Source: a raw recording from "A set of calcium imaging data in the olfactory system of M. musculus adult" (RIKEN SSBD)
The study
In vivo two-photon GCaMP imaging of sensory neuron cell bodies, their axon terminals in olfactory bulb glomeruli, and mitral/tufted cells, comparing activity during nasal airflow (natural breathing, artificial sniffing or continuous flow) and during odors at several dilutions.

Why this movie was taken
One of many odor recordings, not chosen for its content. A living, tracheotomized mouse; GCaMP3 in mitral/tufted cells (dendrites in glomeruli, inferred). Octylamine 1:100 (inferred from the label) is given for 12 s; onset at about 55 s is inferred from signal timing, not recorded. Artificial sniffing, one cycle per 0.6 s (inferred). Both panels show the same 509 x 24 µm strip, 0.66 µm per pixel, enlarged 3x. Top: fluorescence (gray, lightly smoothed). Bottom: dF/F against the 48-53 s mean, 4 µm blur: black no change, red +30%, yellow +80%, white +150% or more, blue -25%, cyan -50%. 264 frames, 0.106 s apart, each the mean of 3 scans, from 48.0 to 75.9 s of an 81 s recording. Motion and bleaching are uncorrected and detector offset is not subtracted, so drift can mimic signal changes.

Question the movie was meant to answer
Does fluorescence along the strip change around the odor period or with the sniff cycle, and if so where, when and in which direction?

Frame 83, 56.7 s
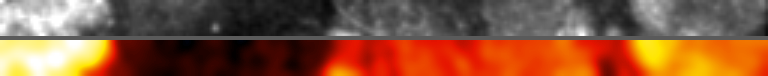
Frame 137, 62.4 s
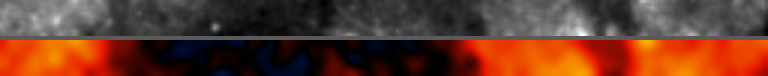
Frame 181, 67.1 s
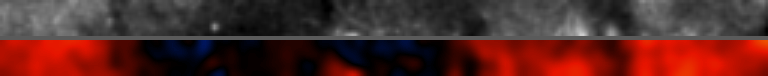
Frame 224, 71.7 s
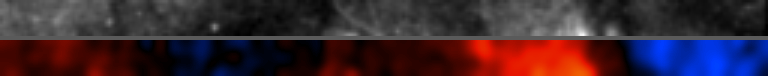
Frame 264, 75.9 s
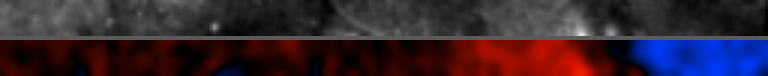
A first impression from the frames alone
An odor-excited glomerulus loses both its airflow rhythm and its tonic calcium after odor end, for at least 8 s. Before odor this glomerulus pulsed with airflow almost as strongly as the first. During odor it rose to about 80-90% above its mean, and it still pulsed to about 34% at 67.2 s. It crossed its mean near 67.7 s, reached about -18% by 68.9 s, and stayed near -19% and almost flat until the end. The first glomerulus keeps pulsing, so airflow still reaches the nose. The notes report the same fall in three repeats. The switch is abrupt at odor end although the response had adapted slowly, so gradual fatigue alone explains it poorly. Guess: odor leaves the airflow-sensitive axons hyperpolarized or desensitized, and residual odor current hides this until it stops; alternatively, lasting presynaptic or periglomerular inhibition. Removing tonic drive also suggests that much of the 'resting' calcium was airflow-driven.

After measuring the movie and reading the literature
Odor end silences one glomerulus's airflow rhythm
In four of four trials in one mouse, one of two olfactory-bulb patches that pulse with each artificial sniff is excited by an odor, then falls quiet and dim when the odor stops and stays so for about 8 seconds, until the recording excerpt ends, while its neighbor still pulses, though more weakly.

What is untested comes first: no blank valve switch, airflow record, axon signal, second odor or second animal was available, and the source paper could not be read. The cause is therefore inferred.

What is seen: two neighboring glomeruli brighten and dim with each artificial sniff, almost equally before odor (7.4% and 6.6%). Octylamine excites both. At odor end they part. The second peaks a last time at +34%, crosses its earlier mean 12.2 s after response onset and settles at about -19%. In 4 of 4 trials, 240 of 240 later post-odor frames lie below the lowest pre-odor frame, with no recovery before the excerpt ends about 8 s later. More than 90% of the rhythm is lost. A planted rhythm of one tenth the original size would have been found in 92-100% of phases; no other frequency appears; small blocks agree; and the brighter edge, well above the dark level, loses its rhythm too. The strip, the averaging and the display therefore did not produce it. A weak residue is possible: the late window exceeds its null in 2 of 4 trials.

Two parts of the first reading need changing. The first glomerulus still pulses, so air moves, but its amplitude falls, its level rises and its phase drifts. It is an imperfect control, and an airflow change at valve closure is not excluded. A third glomerulus pulses slightly after odor at a steadier phase, better evidence that the clock continues. Also, rhythm and tonic calcium need not be separate losses: blurred sniff responses can make up the whole lost level, though the calculation dips slightly below zero and is only a consistency check.

I favor adaptation or afterhyperpolarization of the input neurons, leaving airflow below threshold (40-45%). Against it, odor-time pulses stayed larger than baseline pulses to the end, and the equally rhythmic neighbor was spared silence. Bulb inhibition is close behind (30%): a third glomerulus turns upward within 0.3 s of this one's fall, although the fall comes first in 4 of 4 trials and the first glomerulus rises later. Lingering octylamine (15%) and airflow change (8%) remain.

The nearest paper opened, PMC4585128, shows peripheral adaptation of glomerular odor responses after prolonged odor. Left as new is the silencing of one glomerulus's airflow rhythm and resting level at odor end. The label Fig5-S5 suggests the trace may already be plotted in the source. This is one glomerulus in one mouse: a clear new case of a known kind, not a rule.

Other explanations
1. Lasting inhibition within the bulb (periglomerular, presynaptic GABA-B, or lateral), about 30%. For: only M/T dendrites are recorded; Gmid crosses upward at 12.3-12.5 s, within 0.1-0.3 s of G2's downward crossing at 12.1-12.2 s, so a shared network event is possible. Against: in 4 of 4 trials G2 crosses first, and G1 reaches its minimum later (12.5-12.6 s) before it rises; trial 1, with the smallest G1 rise, has the deepest G2 fall (n=4, weak). G1's rise is thus unlikely as trigger; unimaged glomeruli are not excluded.

2. Residual octylamine inhibiting the G2 receptor or driving inhibition, about 15%. For: amines tend to adhere to tubing and mucosa (established knowledge); G1 stays raised and phase-shifted. Against: the fall is immediate and flat. Untested.

3. Altered airflow or pressure at valve closure, about 8%. For: G1's rhythm is also reduced and phase-shifted in 4 of 4 trials; the valve is time-locked to the odor, so trial 5 does not separate them. Against: G1 and Gmid still pulse. Untested.

4. Focus, drift, bleaching, clipping, averaging or display artefact, under 2%. Against: checks.

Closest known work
PMC4585128 (opened by passages): nearest. 30 s odor reduces later glomerular odor responses (M/T GCaMP2, anesthetized mice) to 70% at 1 min, recovering by 6 min, attributed to peripheral adaptation. Same: glomerular M/T calcium after prolonged odor. Differs: tests a later odor pulse. Left as new: loss of an airflow rhythm and a fall below every pre-odor frame right at odor end, in one glomerulus while its neighbor pulses.

PMC13116878 (opened by passages): basal glomerular calcium depends on sensory-neuron spiking and nasal airflow; nostril plugging lowers it. Differs: slow time scale, awake, no group change for long odor.

PMC3578271 (opened by passages): OFF and INHIBITED responses; of 91 glomerular regions 87% ON, 11% INHIBITED, 2% OFF. Differs: the passages read describe neither excitation followed by lasting silence nor sniff rhythm.

PMC6597857 (opened by passages): artificial inhalation, clean-air responses and suppression in M/T cells. Differs: slow single inhalations; no post-odor loss in the passages read.

PMC7335155 (opened by passages): antagonism in sensory neurons; relevant to rival 2.

PMC5890244, PMC4219419, PMC8127944 (opened by keyword): nothing matching in the passages returned. PMC6038709: no keyword match.

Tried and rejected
Correction to my first draft: it exchanged trial labels. The deepest G2 fall with smallest G1 rise is trial 1 (folder other3), and the bad 0.71 s time constant (misplaced peak; refit 0.44 s) is trial 3 (folder other4).

Rejected: drift or focus; clock-time artefact; hidden rhythm at another frequency, antiphase cancellation, clipping floor.

Raw-data handling: the narrow strip shows only part of each glomerulus and cannot show unimaged neighbors. Averaging 3 scans gives 0.106 s frames, Nyquist about 4.7 Hz, well above 1.67 Hz, so it cannot remove the rhythm; the same processing shows it in G1. The 27.9 s excerpt hides recovery after 75.9 s. The undubtracted detector offset makes percent falls too small rather than creating them.

Not settled: apparent G1 slowing to 1.60 Hz, read as phase drift. Gmid phase is steadier but moves about 5-24 degrees between windows, and Gmid pre-odor rhythm exceeds its null in trial 5 (0.39 vs 0.27), so "gains a rhythm" means from at or near null. Ten searches found no open copy of the source.

